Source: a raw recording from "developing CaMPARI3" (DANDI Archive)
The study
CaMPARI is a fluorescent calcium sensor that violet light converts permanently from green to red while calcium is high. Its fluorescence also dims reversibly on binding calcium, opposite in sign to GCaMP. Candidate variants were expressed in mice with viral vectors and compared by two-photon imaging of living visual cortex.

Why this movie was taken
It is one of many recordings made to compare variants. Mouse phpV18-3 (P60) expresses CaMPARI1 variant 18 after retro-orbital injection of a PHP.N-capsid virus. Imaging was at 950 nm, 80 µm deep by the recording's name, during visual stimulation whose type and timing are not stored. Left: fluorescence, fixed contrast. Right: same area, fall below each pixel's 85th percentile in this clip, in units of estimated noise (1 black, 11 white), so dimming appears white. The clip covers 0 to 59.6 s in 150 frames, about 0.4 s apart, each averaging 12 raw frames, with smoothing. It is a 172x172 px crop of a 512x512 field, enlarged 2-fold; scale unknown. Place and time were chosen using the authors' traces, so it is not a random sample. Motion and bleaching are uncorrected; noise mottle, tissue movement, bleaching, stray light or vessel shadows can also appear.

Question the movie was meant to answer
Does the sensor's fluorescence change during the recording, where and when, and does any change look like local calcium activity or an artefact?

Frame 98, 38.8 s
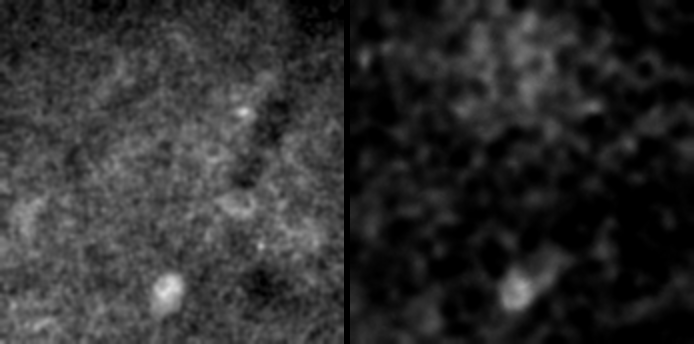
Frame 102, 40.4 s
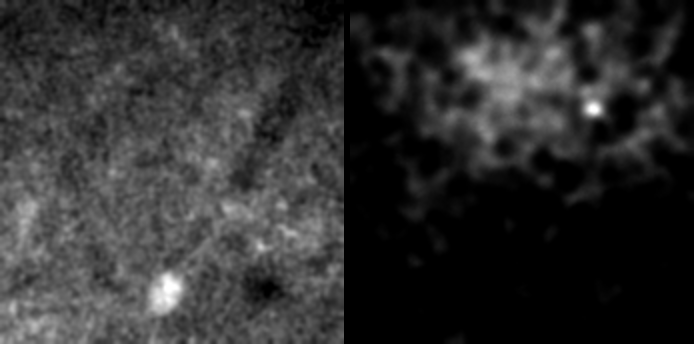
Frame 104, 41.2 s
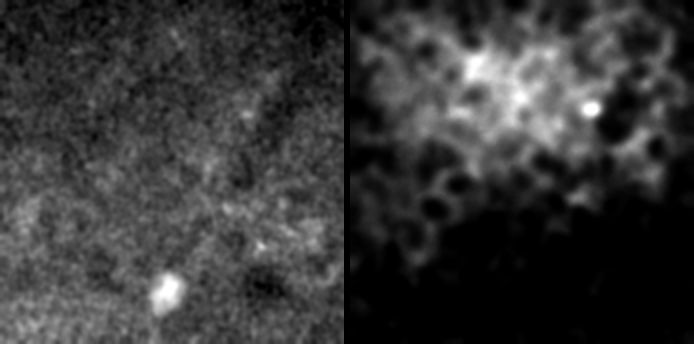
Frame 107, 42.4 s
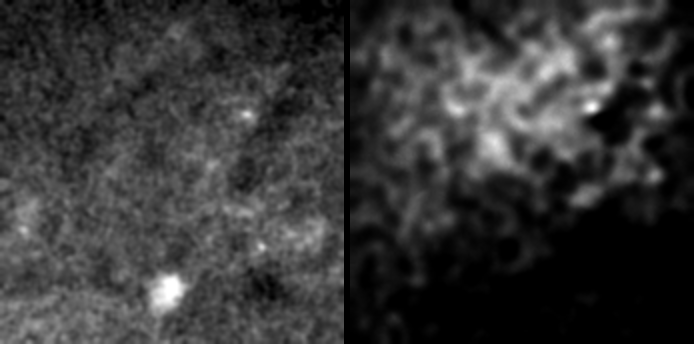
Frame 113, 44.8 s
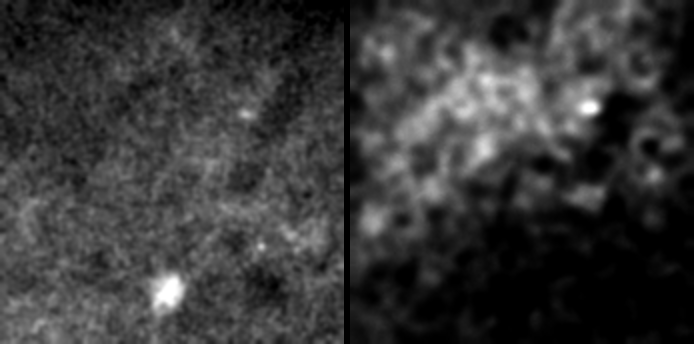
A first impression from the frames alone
Neuropil enters a lasting dim state with a slow, haemodynamic-like time course as the tissue spreads apart. Seen: a regional loss starts at about 38.4 s, rises smoothly over about 3 s to roughly a tenth of raw signal, peaks with the displacement at 41.2-42.4 s, then relaxes slowly and incompletely to 59.6 s. Structures on opposite flanks of the dim region move apart. Established: dilation of cortical vessels can displace tissue and lower even calcium-insensitive fluorescence (PMC12119086). Inference: a rise over seconds with a long tail suits an arteriole dilating above or beside the plane better than an abrupt body movement or a synchronous calcium response. If so, an ordinary CaMPARI field contains a vascular signal with the same sign as the sensor's calcium response and a similar size, which could be counted as sensor response.

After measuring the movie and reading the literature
Brain patch dims while its tissue shifts
In 1 of 6 clips of mouse visual cortex, a patch of tissue dimmed within about four seconds and stayed dim while the tissue beside it shifted unevenly, so not all of the change can be the calcium sensor's, though whether a blood vessel or a movement of the brain caused it is untested.

What cannot be tested comes first. This clip has no vessel dye, no calcium-insensitive colour, no depth stack and no movement record, so the cause of the event remains inferred. It is one event in 1 of 6 clips.

CaMPARI darkens when calcium rises, so anything else that darkens tissue can pass for activity. The first reader saw half of the field dim and spread apart from about 38 s and suggested a dilating vessel.

The event is real. The core falls 11.6% in raw counts by 41.6 s and remains 8.4% down at the end, relaxing by only about 0.09% per second. With the fitted detector offset the loss may be nearer a fifth, but that is uncertain. The upper right moves about 2 px down and 1 px right, while the upper left and top move left by half a pixel to one pixel. Dimming alone does not fake this motion: three dimmed control windows gave only baseline-level flow. Nor does the motion fake the dimming: shifting the baseline image by the measured flow changes regional brightness by at most 1.3%, and blur by averaging leaves it unchanged.

Details differ from the first account. The fall has two steps. The first coincides with a dip in the bright soma and may contain calcium activity; in the second the patch darkens further while the soma and lower right brighten. The strongest divergence is about 26 px from the dimmest point, and the dark band does not widen.

Calcium alone would not move tissue. A vessel or blood-volume change would explain dimming and outward motion together, and each effect is published: PMC12119086 for dimming and PMC7441569 for displacement. An expanding pattern also fits the motion better than an affine one with equally many parameters (0.66 versus 0.42). I put this at about 45%. Against it, no dilating vessel is seen, the fitted centre lies at the crop edge about 70 px from the dim peak, the dark lumen dims less than its flanks, and none of 4 earlier, smaller soma dips was followed by such an event. A shift or tilt of the brain with defocus is almost as likely, about 40%; texture evidence for it is weak.

The other 5 clips, one from the same mouse, show nothing similar, but all are short chosen excerpts. The record does not mention the event and no CaMPARI3 paper was found.

What is left is modest: one example, in an uncorrected CaMPARI recording, of lasting dimming with tissue deformation. It is a known class of confound, here with the same sign as the sensor's calcium response.

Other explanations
1) Posture- or muscle-driven shift, tilt or bulging with defocus, no vessel cause: about 40%. For: sudden and lasting; soma and lower right brighten as the top dims; upper-right texture gain 0.74-0.78 is lower than its roughly 5% raw dimming predicts; post-event residual texture reproduces a little better (core 0.51-0.52 versus 0.31-0.37; upper right 0.46-0.48 versus 0.33-0.35). Against: those residual differences are small and disappear in three other regions (UL, lower right, BL: 0.36-0.41 versus 0.30-0.41); the core's texture loss is largely explained by intensity loss; displacement changes direction across the field. 
2) Sustained neuropil calcium as most of the dimming: about 12%. For: correct sign; first step coincides with a soma dip; other movies show 4-9% raw drops. Against: calcium alone does not move tissue; the soma recovers and brightens while the patch stays dim. A calcium share in the first step is likely. Spreading depolarisation was not tested. 
3) Lateral motion or averaging alone: rejected. Warping the baseline image by the measured flow changes blocks by -0.8 to +1.3%, versus the observed -4 to -10%; blur up to sigma 1.5 px changes the core mean by 0.00%. 
4) Bleaching, laser drift, stray light or display scaling: under 3%; regional, abrupt, two-signed, and present in the left panel.

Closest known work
Nearest: PMC12119086 (opened): GFP imaged by two-photon in mouse cortex changes with vessel dilation; it names haemodynamic occlusion and vessel-driven tissue deformation as confounds and separately discusses brain movement. Differs: GFP and GRAB sensors, population changes around 1%, vessel width measured, visible z-motion excluded, no CaMPARI. It says occlusion dominates and deformation is likely smaller.
PMC7441569 (opened): arteriole dilation displaces tissue radially, 20-80% of wall displacement, without delay (21 vessels, 7 mice). Differs: vessel dyed and seen, no sensor dimming.
PMC7318612 (opened): z-motion in awake V1 raises some structures and lowers others; matches rival 1. Differs: GCaMP synapses, z measured.
PMC9871923 (opened): CaMPARI1 dims with calcium in vivo; passages read do not treat vascular confounds.
PMC9107702, PMC6202339: seen in search only, not opened.
Left as new: one CaMPARI example, cause undecided; nothing new in mechanism.

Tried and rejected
In-plane band dilates: rejected. Rigid translation: rejected (R2 0.28). Neural trigger: 0 of 4 earlier soma dips (-2.6 to -5.6%) had later core loss beyond -1.1% or upper-right motion beyond 0.3 px; those dips were smaller than the -8% one at 38.8 s, so a threshold is not excluded. Clear z-shift from residual texture: 0.50 versus 0.15 shrank with matched windows; weak support only. First dim-only flow control (rms 0.45 px, untrimmed) looked worrying; repeated with trimmed edges on three windows it is 0.24-0.26 px, the same as baseline. Correction: my first report said the radial model has more freedom than affine; both have 6 parameters.
Processing: 12-frame averaging and smoothing can blur texture (gain 0.84 at sigma 1.5 px) but not lower a regional mean. The excerpt was chosen to contain the clearest dip, so its frequency cannot be estimated, and the crop hides the expansion centre. The right panel's percentile baseline was not used for any measurement.

